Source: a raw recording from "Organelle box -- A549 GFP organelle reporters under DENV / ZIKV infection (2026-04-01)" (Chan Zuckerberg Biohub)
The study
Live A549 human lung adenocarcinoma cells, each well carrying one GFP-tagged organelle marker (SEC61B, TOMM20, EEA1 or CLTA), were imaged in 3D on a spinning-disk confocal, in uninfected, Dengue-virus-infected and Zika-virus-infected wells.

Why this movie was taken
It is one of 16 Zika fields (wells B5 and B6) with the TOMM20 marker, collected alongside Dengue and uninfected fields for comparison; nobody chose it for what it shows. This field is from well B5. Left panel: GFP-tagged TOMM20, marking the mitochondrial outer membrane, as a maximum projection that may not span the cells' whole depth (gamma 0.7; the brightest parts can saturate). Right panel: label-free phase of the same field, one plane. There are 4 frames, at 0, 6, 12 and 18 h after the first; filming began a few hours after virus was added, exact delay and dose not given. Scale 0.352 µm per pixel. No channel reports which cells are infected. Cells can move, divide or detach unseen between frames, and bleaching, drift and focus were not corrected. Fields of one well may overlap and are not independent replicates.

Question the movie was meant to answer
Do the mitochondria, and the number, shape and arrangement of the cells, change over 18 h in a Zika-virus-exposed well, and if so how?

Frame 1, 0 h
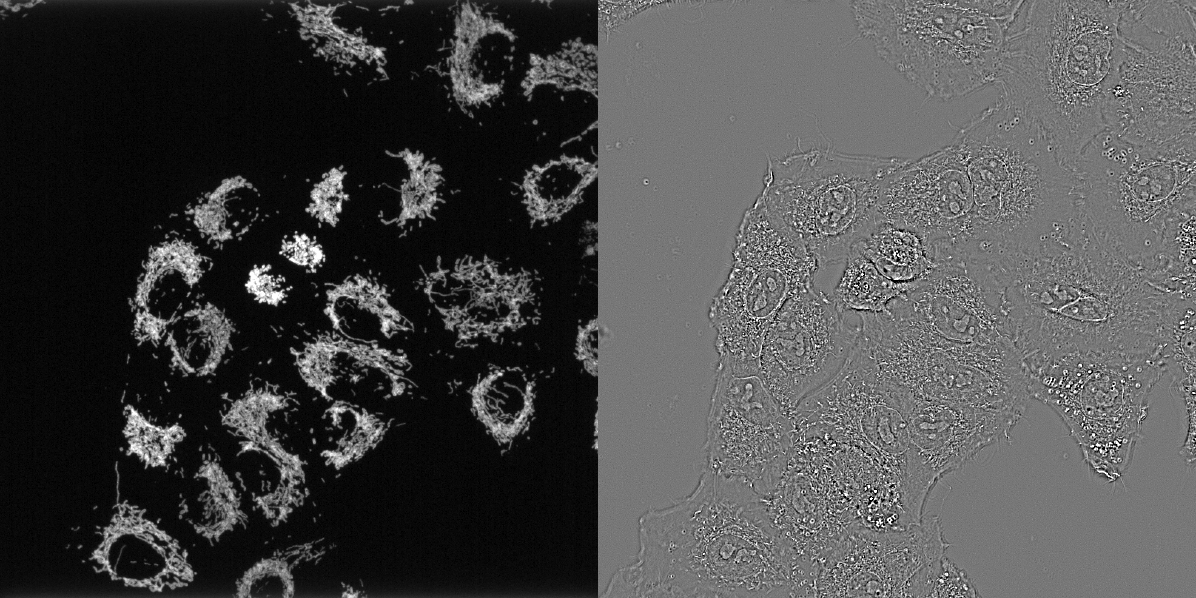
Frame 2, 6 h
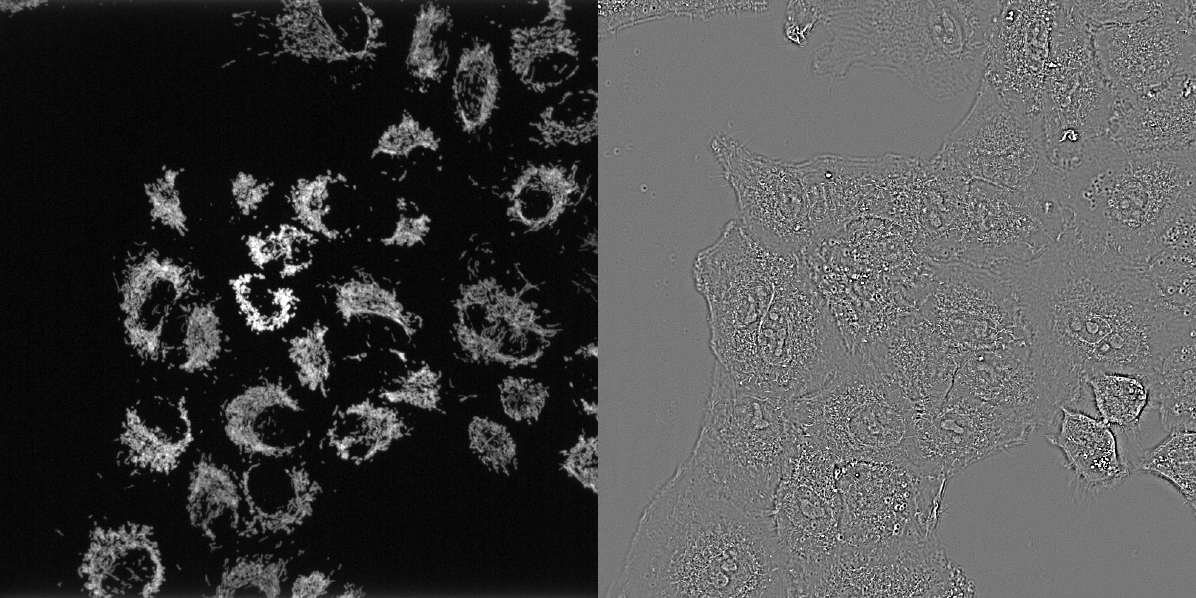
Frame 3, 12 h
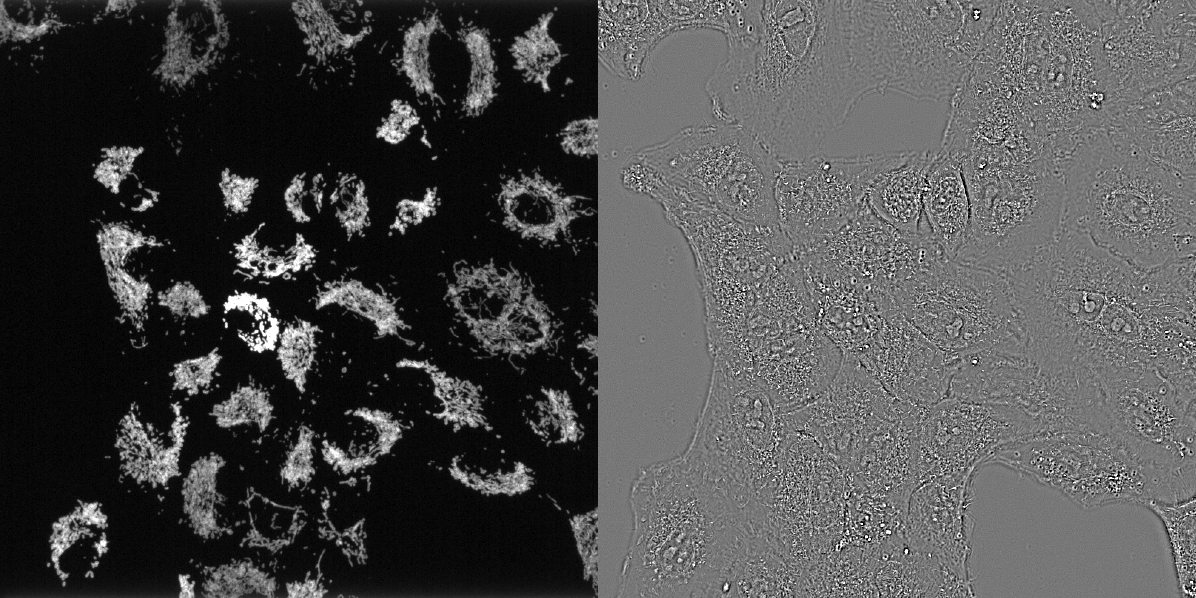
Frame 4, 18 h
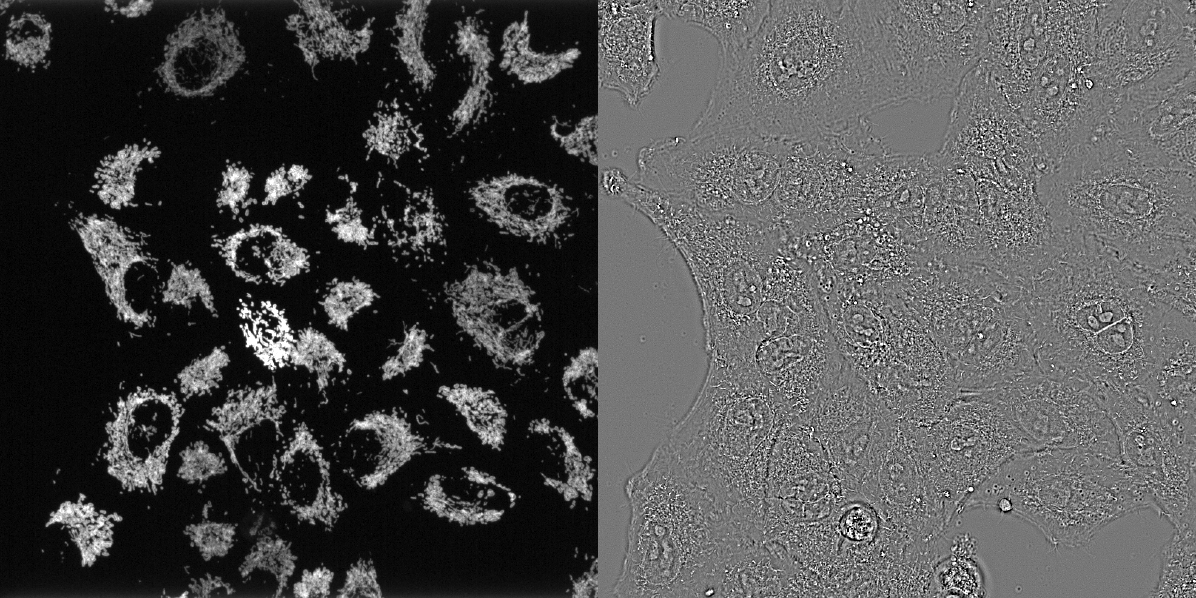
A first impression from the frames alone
Sparse, thin mitochondrial networks precede probable cell death. Seen: at 12 h two adjacent cells have unusually sparse, thin, branching networks that reach far from the nucleus. At 18 h both are gone; a small granular rounded body lies where one was, and another rounded body lies close to the other. Established: dying cells round and can lose mitochondrial structure, and mitophagy can reduce mitochondrial mass. Inference: low mitochondrial mass may mark cells close to death, possibly sisters sharing a deficit. The sparse tubules were still connected, so this would be depletion rather than the usual fragmentation before death.

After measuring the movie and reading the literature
One granular cell thins its mitochondria, probably dies
In a dish exposed to Zika virus, one of two cells with unusually sparse mitochondria probably became a shrunken round body six hours later, but it already looked granular 12 hours earlier, its neighbour's fate is unknown, and no other movie opened showed the same sequence.

The test that the claim most needs, whether sparse cells die more often than comparable neighbours, could be run only on milder cases and came out against it. Of the ten least dense automatically outlined mitochondrial clumps with a later frame, none became a rounded dying body; nine had live-looking flat cells at or near the place and one was not traced. None was as sparse as the two cells in question, so the exact state remains untested outside this movie. Death, infection and mitophagy cannot be tested here.

The sparse cells themselves are real. At 12 h both carry connected tubules round a large empty centre, with local fill of 0.28 and 0.30 against a median of 0.55 in 157 clumps (hand boxes against automatic outlines).

One of the two can be followed. The left cell has clusters of bright granules in phase from the first frame, so it looked unusual at least 12 h before it looked sparse. Between 6 and 12 h its mitochondrial area falls from 213 to 134 square µm, in every outline and threshold tried, while the field brightens. An apparent earlier fall disappears with a stricter outline and is withdrawn. At 18 h a 13 µm, granular, dim round body lies close to its last position. Probable death is an inference. The very low final signal may partly come from a raised cell leaving the projected depth, and projection could in principle also thin a spread cell at 12 h, though its tubules are sharp and their brightness per pixel hardly changed.

The right cell's fate is unknown. The second round body lies 19 µm away, is cut by the border and holds bright textured GFP; a nearby flat cell fits as well. No sister relation is supported.

None of five other movies showed the sequence. A loose-network cell with granules in the uninfected well and vacuolated cells in the other Zika well persisted, and a Dengue-well cell had a dense network six hours before breaking up. That low mitochondrial mass marks imminent death is therefore not supported.

The nearest paper opened reports reduced, fragmented networks before apoptosis in Zika-infected neural cells (PMC7785723). Zika NS4A lowers mitochondrial mass in trophoblast cells (PMC10539660), while in HeLa cells under TRAIL mitochondria-rich cells die more (PMC5785974). What is left as new is a connected rather than fragmented network in one probably dying cell of unknown infection, seen at one time point. A census with death and infection markers, full depth and shorter intervals would decide it.

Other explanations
1. Chance pairing (about 22%): sparseness is the tail of normal variation and L merely died. FOR: 0 of 10 mildly sparse clumps preceded a dying body; R's death is unproven; a loose-network cell with similar granules in the uninfected well and vacuolated cells with scattered mitochondria in Zika well B6 persisted through four frames; a Dengue-well cell (B4) had a dense network six hours before it broke up. AGAINST: L lost area just before rounding.
2. Projection or cell-shape effect (about 12%): mitochondria of a spread or raised cell fell outside the projected depth. FOR: the archive says the projection may not span the depth; the 18 h body is blurred and dim; other rounded dying-looking bodies are dim too. AGAINST: L's tubules are sharp at 12 h, and per-pixel brightness hardly changed.
3. Misidentity or mitosis (about 6% for L; for R, misidentity is about as likely as identity). FOR: 6 h gaps, crowded cells. AGAINST for L: granules, position, small size, dim GFP.
4. Zika-driven mitophagy or vacuolating death is a possible cause within the best explanation, untested. Sisters sharing a deficit: no evidence; L is matched from 0 h and no division linking it to R was seen.

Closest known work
Nearest: PMC7785723 (opened in passages). Zika-infected neural stem cells and SNB-19 cells have fewer mitochondrial networks and a smaller mitochondrial footprint, with fragmentation before apoptosis. Same: reduced network before death under Zika. Differs: short rods and puncta, populations at fixed times, known infection. Left as new here: only that one cell's reduced network was still made of connected tubules, infection unknown.
PMC10539660 (opened in passages): NS4A triggers mitophagy and lowers mitochondrial mass in JEG-3 cells. Same: less mitochondria. Differs: bulk assays, no single-cell fate.
PMC5785974 (opened in passages): in HeLa under TRAIL, cells with MORE mitochondria were more prone to die. Same: content followed to single-cell fate. Differs: opposite direction and another stimulus.
PMC5059116 (not opened; abstract): mitophagy precedes apoptosis in drug-treated HepG2. Same order; different trigger.
PMC7697661 (not opened; abstract): vacuoles and death in Zika-infected neural progenitors.

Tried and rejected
A steady GFP decline from 0 h, which my first draft stated, is withdrawn: a check shows the 0-to-6 h fall depends on the outline. Clump census by area and hull: merged touching cells, could not isolate L or R. Window search: over 100 flags, mostly window edges and ordinary rings; only the top 15 with a later frame were viewed; no rate computed. Trace-back of five rounded or granular bodies in other movies: one had a dense network six hours before, one had almost no visible GFP throughout, the other three could not be assigned to a prior cell. Field bleaching: rejected for 6 to 12 h, as the field brightened. Death of both cells and sister relation: not supported.

